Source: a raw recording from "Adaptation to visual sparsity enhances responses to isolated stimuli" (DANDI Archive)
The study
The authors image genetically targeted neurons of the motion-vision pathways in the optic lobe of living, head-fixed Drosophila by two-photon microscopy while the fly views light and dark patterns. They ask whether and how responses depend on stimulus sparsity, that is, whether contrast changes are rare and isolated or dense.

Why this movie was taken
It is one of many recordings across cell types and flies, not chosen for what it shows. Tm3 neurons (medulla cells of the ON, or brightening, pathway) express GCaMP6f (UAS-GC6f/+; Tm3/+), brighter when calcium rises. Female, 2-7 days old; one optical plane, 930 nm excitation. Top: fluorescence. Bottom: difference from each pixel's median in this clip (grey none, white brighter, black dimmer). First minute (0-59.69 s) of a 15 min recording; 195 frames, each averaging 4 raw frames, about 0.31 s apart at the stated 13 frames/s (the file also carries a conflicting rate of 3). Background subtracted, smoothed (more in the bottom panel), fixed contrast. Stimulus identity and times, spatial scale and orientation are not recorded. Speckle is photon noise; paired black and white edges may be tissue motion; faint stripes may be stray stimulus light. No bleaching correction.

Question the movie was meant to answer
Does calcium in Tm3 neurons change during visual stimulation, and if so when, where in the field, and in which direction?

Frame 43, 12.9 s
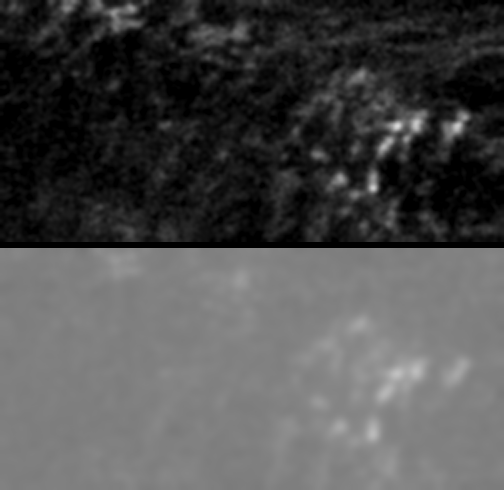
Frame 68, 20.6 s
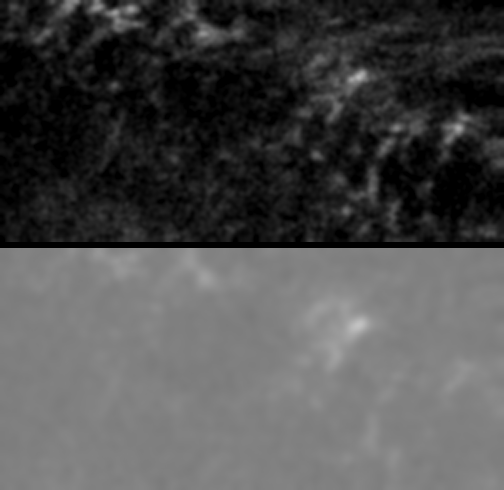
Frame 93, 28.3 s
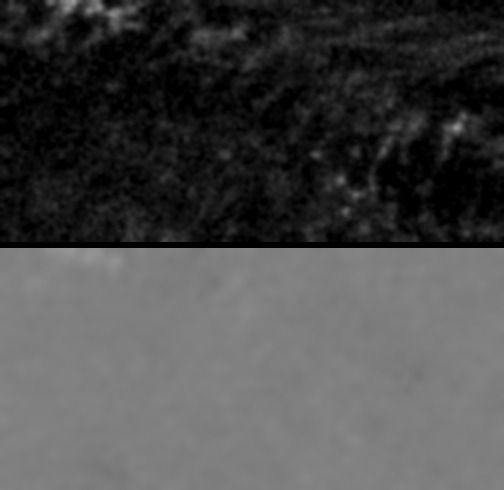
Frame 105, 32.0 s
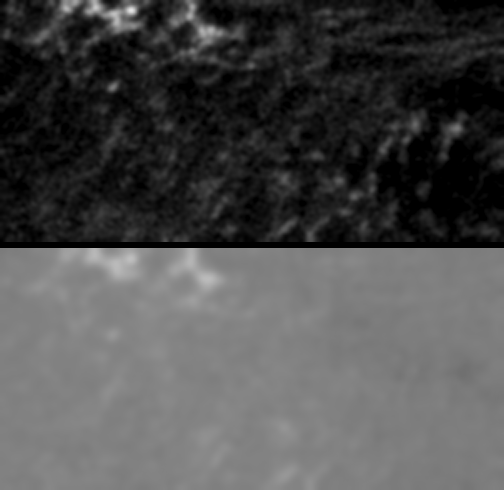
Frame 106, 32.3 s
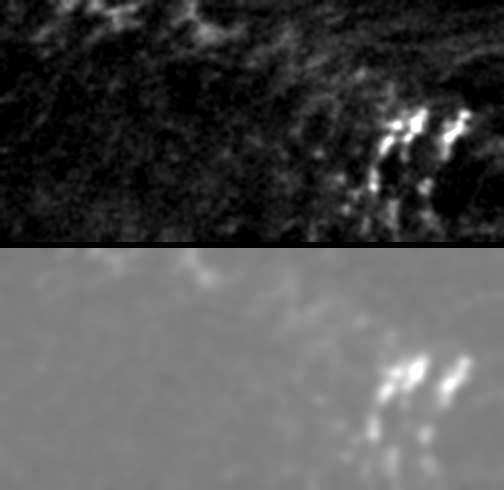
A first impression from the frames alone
The same Tm3 groups are recruited in opposite orders in different events. Seen: the edge side precedes the gap side at 7.4-7.7, 32.0-32.3 and 56.3-56.6 s, whereas the gap side precedes the edge side at 12.9-13.8 and 37.5-37.8 s. At 56.3 s the active cells form a band running inward from the edge clusters; at 56.6 s a chain toward the gaps and the gap group itself are active. Fixed delays cannot give both orders. Inference: a contrast edge sweeping across retinotopic columns in different directions; separate local brightenings in turn also fit.

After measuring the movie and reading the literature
Tm3 activity crosses columns in alternating directions
Activity crosses the fly's Tm3 cells one way and then the other about every six seconds, at matching moments in other flies, most likely because a pattern was swept back and forth across the fly's view, although no stimulus record confirms it.

The two tests that would settle the cause, a stimulus record and each process's receptive field, cannot be run from these files. The order of activation is seen; the moving stimulus is inferred.

Tm3 cells sit in columns, each looking at one part of space. A pattern moving across the view should light columns in turn, and in the opposite turn on its way back. In this movie the left clusters lead the gap group at frames 25, 105 and 184, and the gap group leads at 43 and 123: five of five named events. Half-rise time rises from left to right in the first three (rho +0.86 to +0.89) and falls in the other two (-0.80, -0.94). In blocks active in both kinds, order inverts in six of six pairs, which rules out fixed delays. A tile test that allows for smoothing holds in five of five, and the less processed top panel agrees.

Four events fill a cycle of about 24.3 s. Including the weaker events and three more flies, the expected alternation passes the tile test in 28 of 37 events: 7 of 9 here, 8 of 9 in Tm3 878, 10 of 10 in Mi1 716, but only 3 of 9 in Tm3 906. It is not found in Mi1 771 or T4/T5 670, whose protocols are unknown. Event times agree best at zero lag between this fly and the other two Tm3 flies, clearly for 878 (0.66, next 0.43) and narrowly for 906 (0.38, next 0.32). Spontaneous activity is therefore unlikely.

Averaging four frames turns a smooth sweep into steps but keeps its order in simulation; it could not reverse order from one event to the next. Image shift is at most 1.4 display pixels and saturation is small. Separate flashes shown in turn remain possible, though each half of the responding area keeps the gradient in 18 of 21 strong events.

Some activity does not fit the cycle: frame 15 brightens both sides at once, and local activity appears between events. The weaker events are poorly resolved here; C1 and D1 fail, and D is hardly above null. Dark edges driving an ON cell is thus only a guess.

The nearest work opened shows ON medulla cells answering edges in every direction. Retinotopic cells following a moving stimulus is ordinary. The source paper was not reached, only its abstract, which does not mention a sweep.

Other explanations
(1) Separate local brightenings shown in turn, about 0.09. For: no stimulus record; onset in the main movie looks two-stepped (about -0.5 then +0.5 frame). Against: simulated smooth sweeps become stepped in the same way after 4-frame averaging; gradients persist within halves in 18 of 21 A/B events; 878 A2 is graded over 825 blocks (R2 0.86).
(2) Spontaneous travelling activity, about 0.02. For: some activity is off-cycle. Against: zero-lag match across three flies.
(3) Motion, focus or stray light, about 0.01. For: shifts up to 1.4 display px. Against: tens of grey levels confined to processes, while the fibre patch stays near 0-2.
(4) Fixed response delays. Excluded for the A/B events of this movie: they predict positive A-B correlation, and 6 of 6 pairs are negative.
(5) C and D are another axis or stimulus rather than the same axis at weaker drive: open, about 0.35. For: C1 tile p=0.41, D1 p=0.094, C2-D2 +0.17, A3-D2 -0.18. Against: A1-C1 0.80, A2-C2 0.79, B1-D1 0.73 (n=21), B2-D2 0.56.
Averaging and excerpting: a fixed 4-frame average or a fixed scan order blurs or offsets onset equally in every event, so it cannot reverse order between events (inference; simulation in a check kept order at all four phases). The one-minute excerpt limits counts to 2-3 repeats per event type.

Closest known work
Nearest: PMC13211874 (opened, passages). Medulla ON columnar cells C2/C3 respond to ON edges in eight directions with no direction preference; Mi1 has a fast ON receptive field. Same: non-direction-selective ON medulla cells answering moving edges. Differs: C2/C3, not Tm3; no onset-order map in the passages read. What is left as new: only the description of this order in this recording.
PMC5737883 (opened, passages): Mi1 and Tm3 as T4 inputs with transient responses; no retinotopic sweep in the passages read.
PMC8371135 (opened, passages): ON and OFF bar receptive fields in Tm9, another cell.
PMC6823504 (opened, passages): Mi1 imaged at about 13 Hz under full-field flicker.
PMC3088675 (not opened; search opening): the visual system is built of retinotopic columns. Sequential activation by a moving edge follows from this (established knowledge).

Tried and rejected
Fixed delays (6 of 6 A-B pairs negative). Spontaneous activity (zero-lag match in three flies). Tissue motion and saturation. Two-step appearance as proof of two flashes (averaging makes it). Reading 'edge' and 'gap' as anatomical depth: the gradient mainly runs along x. Sweep in 906: mostly not demonstrated, as few blocks respond. Sweep alternation in Mi1 771 and T4/T5 670: tested, not found.

